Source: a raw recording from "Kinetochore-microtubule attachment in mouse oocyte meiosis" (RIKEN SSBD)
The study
The authors ask how the stability of kinetochore-microtubule attachments is regulated over time during meiosis I in mouse oocytes, including the roles of kinases and of the phosphatase PP2A-B56 at kinetochores.

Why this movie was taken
It is one of a set of live confocal recordings of oocytes expressing mNeonGreen-Nsl1, PP2A-B56ε-mNeonGreen or PP2A-B56ε-mNeonGreen-Nsl1. Nsl1 is a kinetochore protein, so the double fusion is presumably meant to place the phosphatase subunit there, with the others for comparison. The file name lists more than one construct, and which one this oocyte had is not recorded. Left panel: fluorescence, a maximum projection of 17 planes 1.5 µm apart; green is the fusion, magenta is H2B-mCherry (chromosomes). Right panel: transmitted light, middle plane only. Field 30 µm, 0.068 µm per pixel. 90 frames about 10 min apart, 0 to 891.7 min; the stage at time 0 is not recorded. Depth is lost in the projection, and microtubules are not labelled. Whole-field jumps are probably the microscope re-centring. Images are smoothed, gamma 0.8, with fixed contrast per channel set for this movie; bleaching is uncorrected. It was not selected for its content and may be uneventful.

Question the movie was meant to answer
Where is the green fusion and how does its signal change over time, and how do the chromosomes behave in an oocyte expressing it?

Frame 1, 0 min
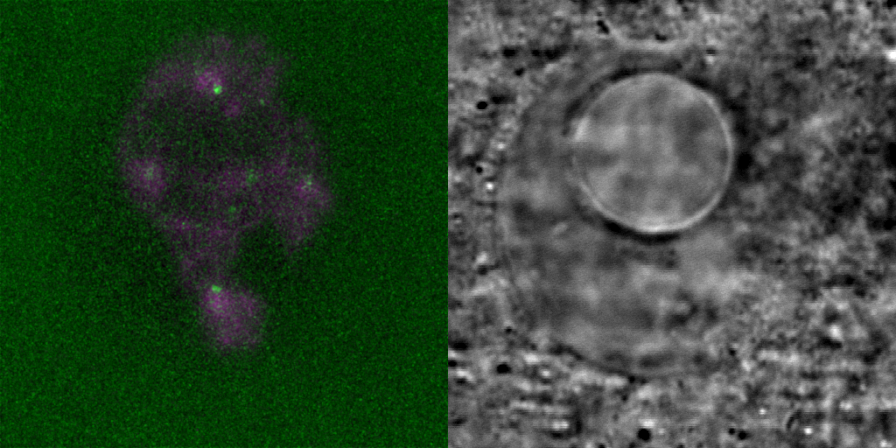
This is a fully grown mouse oocyte still held in prophase I, before germinal vesicle breakdown. Transmitted light shows the large nucleus with its boundary intact and a single big, smooth nucleolus about 11 µm across. H2B-mCherry marks diffuse, uncondensed chromatin that wraps around the nucleolus, which stays dark, and thickens into a few denser masses. These are probably chromocentres, where the pericentromeric heterochromatin of several chromosomes gathers.

The fusion is spread through the cytoplasm and weaker inside the nucleus, so most of it is probably kept out by the nuclear envelope. Even so, a few nuclear foci sit on or beside the dense chromatin, two of them much brighter. They are far fewer than the kinetochores of 20 bivalents, which suggests clustered centromeres that already hold some fusion, as Nsl1, part of the Mis12 complex, could allow. Small aggregates are not excluded, and the foci cannot tell us which construct is present.

Normally, Cdk1 activation dissolves the envelope, the bivalents condense, and a spindle assembles over hours. Kinetochore attachments begin unstable and firm up as Aurora-kinase phosphorylation is countered by PP2A-B56. The experiment asks whether phosphatase placed at kinetochores changes that timing, and with it alignment and segregation.

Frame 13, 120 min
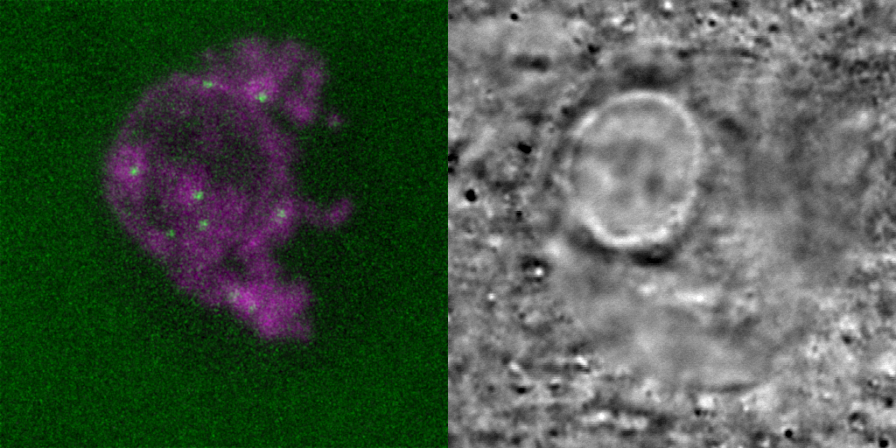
The oocyte is still in prophase I after two hours. The nucleolus persists, granular cytoplasm still stays out of the smooth nuclear area, and the fusion remains weaker inside the nucleus, so the envelope is probably still a working barrier. Resumption usually brings envelope breakdown within an hour or two of release from high cAMP, but the release time here is unknown.

H2B-mCherry rises steadily on the chromatin, probably because newly made histone is being incorporated. Some compaction may contribute, but no separate bivalents are visible. The chromatin shell around the nucleolus shifts gradually and extends a small arm into the nucleoplasm, consistent with slow nuclear rotation or chromatin movement. The nucleolus looks smaller and less smoothly edged by 120 min; early disassembly is possible, but so is a change in focal plane.

The fusion now marks about seven or eight clearer foci, mostly on dense chromatin. Their persistence there favours clustered centromeres over random aggregates and suggests some loading before any spindle forms.

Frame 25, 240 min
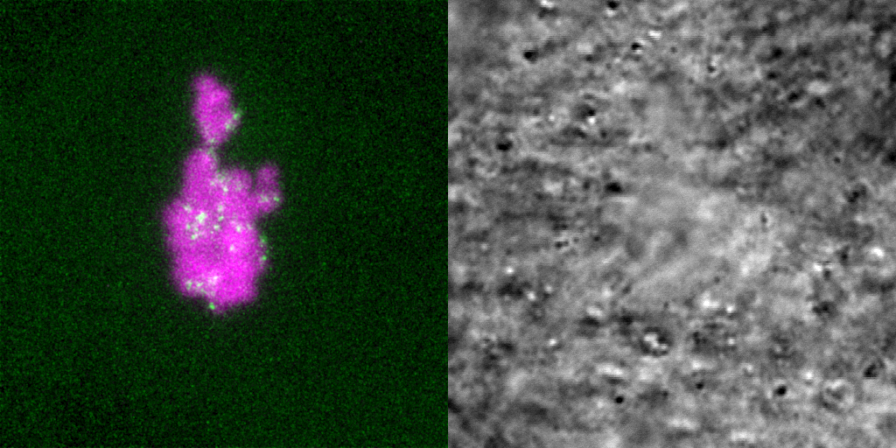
The oocyte has resumed meiosis. Its nuclear envelope broke down between 190 and 200 min, when the nucleolus vanished and granular cytoplasm began entering the clear nuclear area. The nucleolus was still large, round and sharp at 190 min, so its ragged look at 120 min was probably focus, not early disassembly.

The chromatin then collapsed from a shell into one compact mass within about 20 min: its projected area halved between 190 and 210 min, with H2B-mCherry brightening sharply, then stayed nearly constant. Cdk1-driven condensation probably explains much of this, though cytoskeletal forces could help gather it. One lobe now hangs by a narrow neck; single bivalents are unresolved and nothing is aligned.

At 200 min the fusion briefly formed a diffuse halo around the chromatin, brighter than the cytoplasm where it had been dimmer before. This is probably soluble protein filling the organelle-poor former nucleoplasm. The halo was nearly gone by 210 min, and the cytoplasmic signal kept falling, from redistribution, bleaching or imaging depth.

The nuclear foci grew from about eight at 120 min to roughly sixteen detectable ones just before breakdown, then split into about thirty small puncta by 240 min. This strongly supports clustered centromeres separating into individual kinetochores that carry the fusion.

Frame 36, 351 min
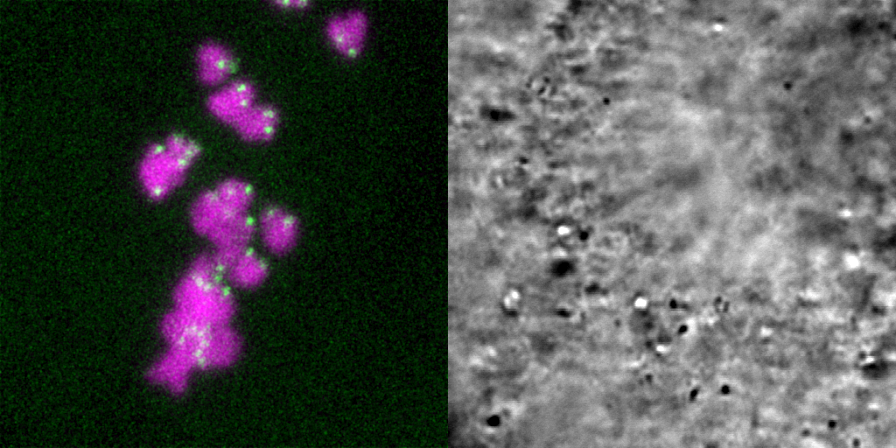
The oocyte is in prometaphase I, and its chromatin is now loosening into separate bodies, about two and a half hours after envelope breakdown. The lobe on the narrow neck broke free by 260 min, resolved into two joined bodies by 281 min, and moved away faster after 311 min, to the edge of the field. The rest followed more gradually, while one large clump stayed together. The array has lengthened from about 16 to at least 26 µm.

Next to it, an organelle-poor, faintly fibrous zone is probably the growing spindle. Many kinetochores face this side, as if attached to its microtubules, though these are unlabelled. In normal oocytes, bivalents usually form a belt around the spindle by this stage. This uneven string could mean scattering along an elongating spindle or poor congression; abnormally stable attachments are one possibility, but the construct is unknown.

The fusion stays as sharp kinetochore puncta, often in close pairs on one face of a body. Few bodies show puncta clearly at opposite ends, so widespread biorientation is not evident.

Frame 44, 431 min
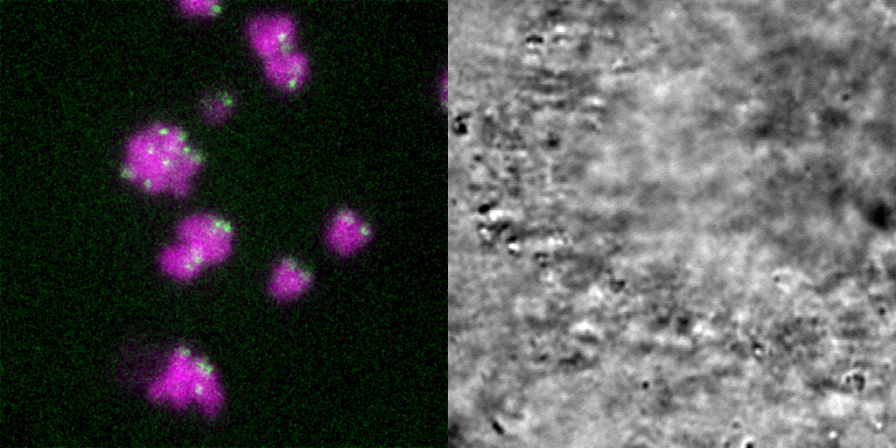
The oocyte is still in prometaphase I about four hours after envelope breakdown, and its chromosomes are scattering further instead of congressing. The large clump narrows, then breaks between 401 and 421 min. Traffic also runs the other way: two neighbouring groups meet by 391 min and round up into one mass, although overlap in depth could exaggerate the contact. The dim bodies are probably leaving the imaged depth, not losing DNA.

Several bodies are now about 3 µm across with two or three puncta, as expected for single bivalents. Their kinetochores still mostly face the organelle-poor zone, with arms pointing outward. The bodies now border that zone instead of forming one string, which could be a loose version of the normal prometaphase belt on a spindle surface, or attachment to one pole or aster.

The fusion stays punctate without clear loss. No plate has formed, and opposite-facing kinetochore pairs remain uncommon, so biorientation seems delayed or defective; whether over-stable attachments cause this is unknown.

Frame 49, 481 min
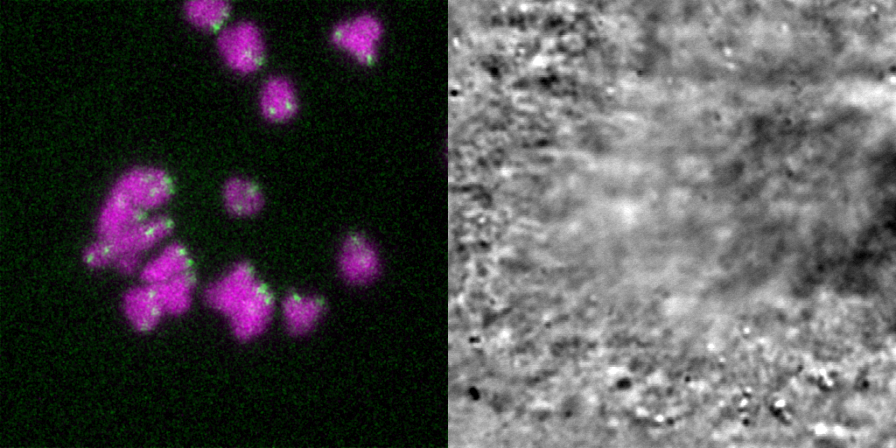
The oocyte is still in prometaphase I, about 4.7 hours after envelope breakdown, but its chromosomes are now gathering instead of scattering further. The outlying lower clump closes on its neighbours, fastest between 451 and 461 min. By 481 min, the bodies form an open arc around an organelle-poor, faintly fibrous zone, so the dispersal noted at 431 min was at least partly reversible. The dim body also brightened again, supporting its return to the imaged depth.

Most kinetochores face into the arc while chromosome arms point outward, and the large mass shows inner-edge puncta with lobes splaying away. Microtubules probably hold the kinetochores from inside. This fits a loose prometaphase belt seen obliquely or end-on, but also chromosomes around a single aster; projection cannot separate them.

Several small bodies carry two separated puncta, sometimes at two corners of the same inner face, so kinetochores may be stretching apart, but biorientation is unproven. The fusion stays punctate without clear loss, and no plate has formed.

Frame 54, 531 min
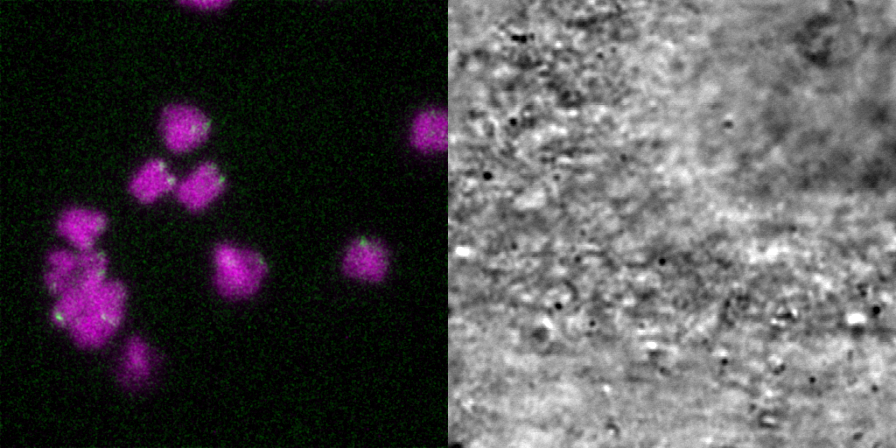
The oocyte remains in prometaphase I, about 5.6 hours after envelope breakdown, and the gathering seen at 481 min has not led to a plate. The large mass quickly opens into distinct bodies by 491 min, then its lower part packs together again. Two bodies near the bottom of the arc separate, and the spacing between upper and lower chromosomes increases after 511 min.

Most bodies still have kinetochores facing the organelle-poor zone. At 491 to 501 min, however, a few slender bodies point into it with fusion puncta near both tips, as in a bivalent whose homologous kinetochores are pulled apart. This is the best hint of biorientation so far, but neighbours overlap in the projection and the shape is lost by 521 min.

The fusion puncta become fewer and fainter at 521 to 531 min, losing roughly 40% of their contrast since 481 min. One small body dims too, but most isolated chromosomes keep their H2B-mCherry brightness and edge sharpness, so loss of whole chromosomes from the imaged depth cannot explain it. Optical blurring that dims small spots more than broad chromatin, bleaching or a real fall in kinetochore-bound fusion all remain possible.

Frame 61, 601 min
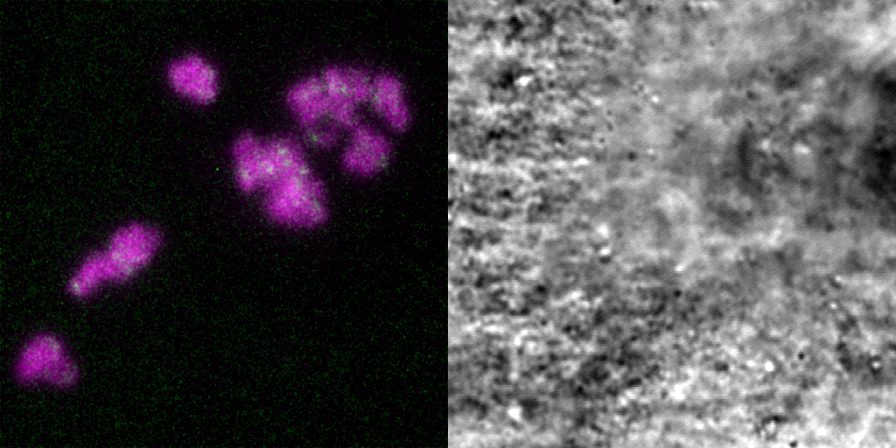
The oocyte is still in prometaphase I, about 6.8 hours after envelope breakdown, with chromosomes dispersing and regathering without forming a plate. The lower group pulls away quickly: its gap from the main set grows from about 5.5 µm to 11 µm by 551 min and about 12.5 µm by 561 min, then shrinks from 571 min. By 601 min two joined bodies have moved back to within about 6 µm of the main cluster and one is left behind, more than 15 µm away. This is not anaphase, because no two matched sets form and the movement reverses. Microtubule pulling is a probable cause, though tilting of the array could exaggerate it.

The main set packs into a curved cluster over the organelle-poor zone, suggesting that most chromosomes remain spindle-associated, while another stays isolated outside it.

Fusion puncta fade to little more than a third of their 481 min contrast at 541 to 561 min, and many faint ones are then visible over the chromatin. This argues against complete loss from kinetochores. The chromosomes stay about as bright in H2B-mCherry, so they have not simply left the imaged depth; optical blurring, bleaching or partial loss could each contribute. Fewer puncta lie on inner edges, perhaps because chromosomes have rotated; biorientation remains unproven.

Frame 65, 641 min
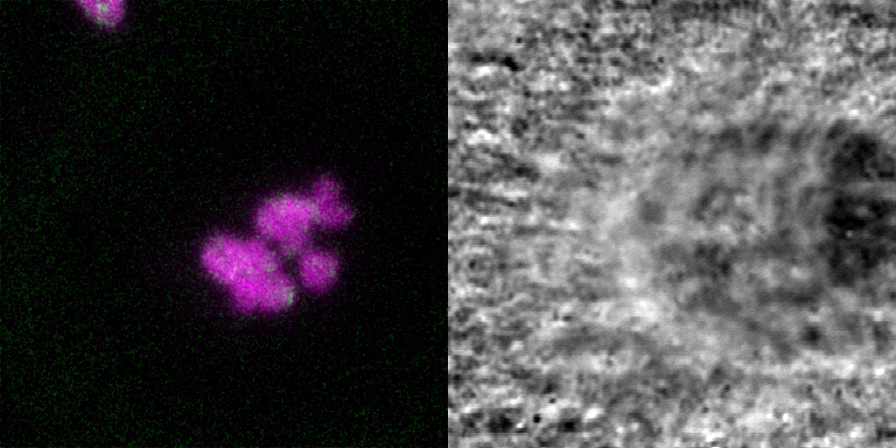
The oocyte is still in prometaphase I, about 7.4 hours after envelope breakdown, and its chromosomes are splitting into a compacting core and stragglers that move farther out. The joined pair edges closer until 611 min, then gains about 6 µm of separation by 621 min, so the return noted at 601 min was temporary. The upper isolated body also recedes and fades, and both are gone by 631 min, through the field edge or out of depth. They diverge from each other as well as the core, so re-centring or core drift alone cannot explain this. The body entering at 641 min could be either straggler.

The core closes its central gap and merges into two lobed masses within the organelle-poor zone. Microtubules probably hold it there, while the stragglers probably lack balanced attachment. No matched sets separate, so this is not anaphase.

The fusion still marks the core as dozens of kinetochore-sized spots, but faint ones, so it has not left the kinetochores; bleaching, optical blurring or partial loss could explain the low signal.

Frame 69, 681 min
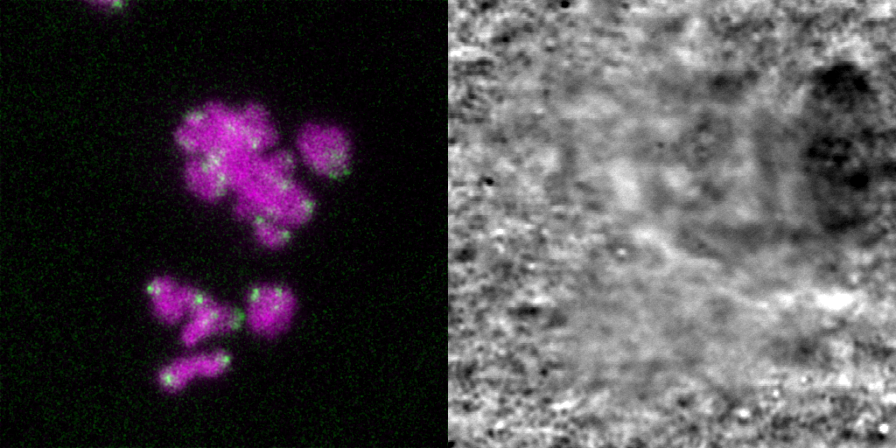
The oocyte is still in prometaphase I, about 8.1 hours after envelope breakdown, and scattered chromosomes are returning to the core. The core first closes into one mass at 651 min. A body next to it at 661 min then probably joins it, while the upper straggler comes several micrometres nearer before stalling. A lower group appears by 671 min, and its rounded member approaches the core. That group has more bodies than the stragglers seen leaving, so some of the compact core at 641 min reflected chromosomes lying outside the imaged volume.

The fusion's puncta are again sharp, nearly three times stronger than at 601 min and back to at least their 481 min level, while H2B-mCherry is little changed. This rules out bleaching or lasting loss as the main cause of the earlier fading; better optics at the present position or reloading of the fusion could explain the return. On the rounded lower body and upper straggler the puncta face the core, as if microtubules pull by the kinetochores.

By 681 min the lower cluster opens, and one slender body about 4 µm long carries puncta at both tips, suggesting a stretched, bioriented bivalent, though overlap could mimic this. One core lobe also separates. No plate or matched sets form, so neither alignment nor anaphase is evident.

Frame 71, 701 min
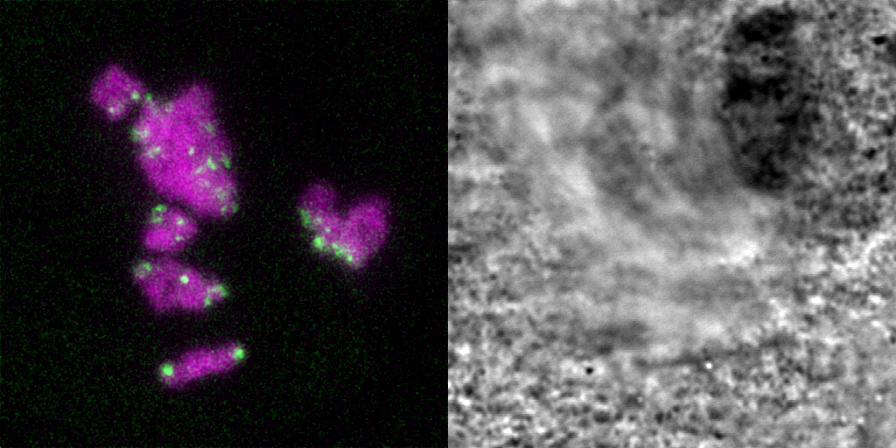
The oocyte is still in prometaphase I, about 8.5 hours after envelope breakdown, but part of its chromosome set now forms a rough row. By 701 min the lower cluster divides into two bodies that lie between the core and the slender body, narrowing their gap to the core.

The slender body gives the best evidence yet for a bioriented bivalent. It keeps one sharp fusion spot at each tip throughout, and the spots separate from about 4 to 5 µm, as expected if opposing microtubule pulls stretch homologues still held by cohesion. It lies across the row, and the lower body also has puncta at both ends, so a crude plate may be forming.

Other chromosomes disagree: one body moves quickly away from the core by 691 min, then appears two-lobed, with all visible kinetochores on one face toward the fibrous zone. This suggests attachment from one side. Strong puncta argue against wholesale fusion loss, and no matched sets separate, so this is not anaphase.

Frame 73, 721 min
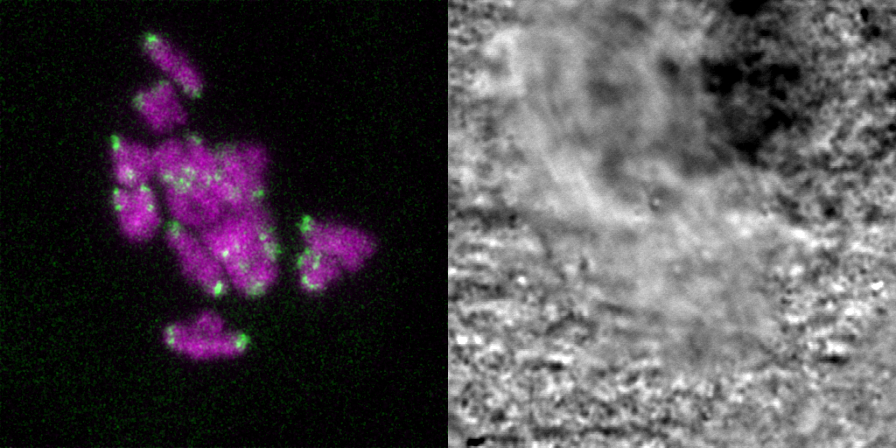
The oocyte is still in prometaphase I, about 8.9 hours after envelope breakdown, but more of its chromosomes now look bioriented. At 711 min the lower body with puncta at both ends resolves into a small rounded body and a second slender one. By 721 min three slender bodies, above, beside and below the core, each carry fusion puncta at both tips, about 5 µm apart. Repeated examples make chance overlap a weaker explanation; these are probably bivalents stretched by opposing microtubule pulls while chiasmata and cohesion hold the homologues together. The lowest also has a central bulge, perhaps arms near a chiasma or an overlapping neighbour.

Their axes still differ, and one swings sharply by 711 min, so they do not share a stable spindle axis. The crude row seen at 701 min has given way to a broader, bent cluster.

The isolated two-lobed body approaches the core, its gap narrowing from about 4.5 to 1.5 µm, with kinetochores leading, consistent with microtubule pulling. Fusion puncta remain strong, and nothing indicates anaphase.

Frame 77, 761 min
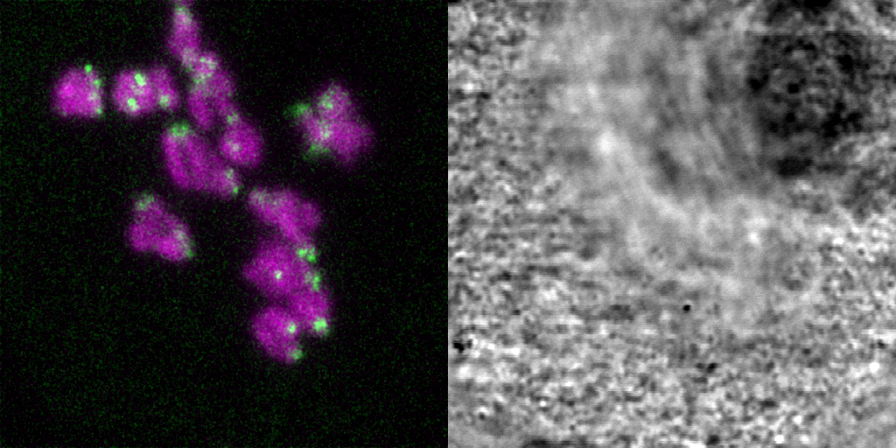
The oocyte is still in prometaphase I, about 9.4 hours after envelope breakdown, and its compact core has opened into separate chromosomes instead of a plate. It spreads through 731 to 741 min, then splits by 761 min into a loose chain of bodies about 24 µm long. The chain crosses the organelle-poor zone, so its chromosomes are probably still spindle-associated. The curved bands in transmitted light curve round a dark, rounded inclusion beside the chromosomes and may be optical, so they are weak evidence for bundled microtubules. In normal oocytes anaphase I is often near or past by now; here no matched sets form.

Opening the core exposes bivalent structure. One body shows two chromatin strands around a gap, with fusion puncta at opposite ends about 5.5 µm apart by 761 min, as in a ring bivalent held by two chiasmata and probably bioriented. A triangular body carries puncta at two corners; their spacing falls from about 5 to 4.5 µm after 751 min, through lost tension or tilting.

Others keep kinetochores on one side, including the lower chain. The fusion remains punctate, so scattering is not explained by its wholesale loss.

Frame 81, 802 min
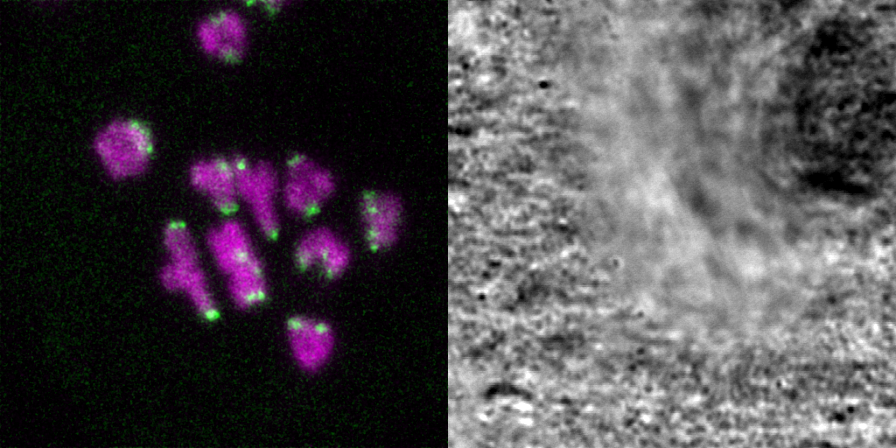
The oocyte is still in prometaphase I, about 10.2 hours after envelope breakdown, but part of its chain has reorganised into a better-ordered group. By 802 min several neighbouring bodies lie side by side across the organelle-poor zone, with roughly parallel long axes, probably because their kinetochores now share one spindle axis. It is the closest approach to a plate so far.

The triangular body explains the change best. Its two kinetochore ends separate from about 4.5 to 6 µm by 771 min and stay near 6.5 µm, so the earlier shortening was temporary. This sustained stretch, with a bulge between, fits a bioriented bivalent under tension, held by chiasmata. Paired fusion puncta at a tip are probably sister kinetochores.

Another body moves into the row after 792 min, but several upper bodies leave the field. The isolated left body and the lowest one keep kinetochores facing the group, suggesting one-sided attachment. Fusion puncta remain strong; no matched sets separate.

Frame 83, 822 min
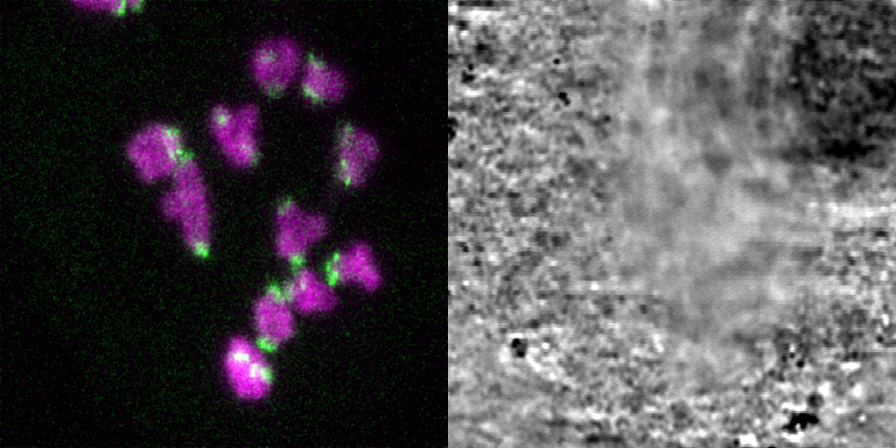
The oocyte is still in prometaphase I, about 10.5 hours after envelope breakdown, and the plate-like row seen at 802 min has broken up. The row first tightens at 812 min as the lowest body moves in, kinetochores leading, while an upper body separates. By 822 min the rest form a crooked chain, so the shared axis did not hold.

In that chain, several chromosomes turn fusion-bearing kinetochores toward a common spot, perhaps a small microtubule focus or minor pole. One of them also has kinetochores at its far end. Beyond it, a thick body moves off quickly, shortening and brightening, probably by tilting toward end-on.

The long bivalent keeps its ends roughly 6.5 µm apart, although a neighbour now overlaps one end. This neighbour is the isolated left body, which closed its gap with its kinetochores facing the group, supporting microtubule pulling. Sustained tension on one bivalent therefore coexists with failed collective alignment. Fusion puncta persist, and no matched sets indicate anaphase.

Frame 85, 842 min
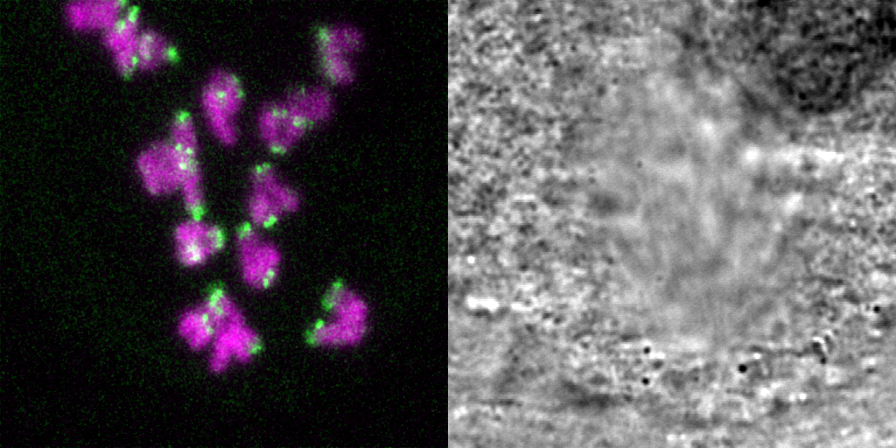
The oocyte is still in prometaphase I, about 10.9 hours after envelope breakdown, and the crooked chain has broken apart. By 832 min the kinetochores gathered at one spot have separated, so the minor pole suggested at 822 min was either short-lived or a chance overlap.

The long bivalent still holds its ends about 6 µm apart, with a neighbour's kinetochores facing its middle. A body below the triangular one now carries fusion puncta at opposite ends, their spacing growing from about 2 to 3.5 µm, through stretching or turning. These three axes are roughly parallel, but the chromosomes sit end to end along the organelle-poor zone, so local biorientation is not producing congression.

Another body moves several micrometres away from the chain although its kinetochores face back toward it, which suggests unbalanced attachment. The thick lower body opens into two lobes by 842 min, so overlapping chromosomes may have contributed to its earlier brightness. Fusion puncta remain strong, and no matched sets separate.

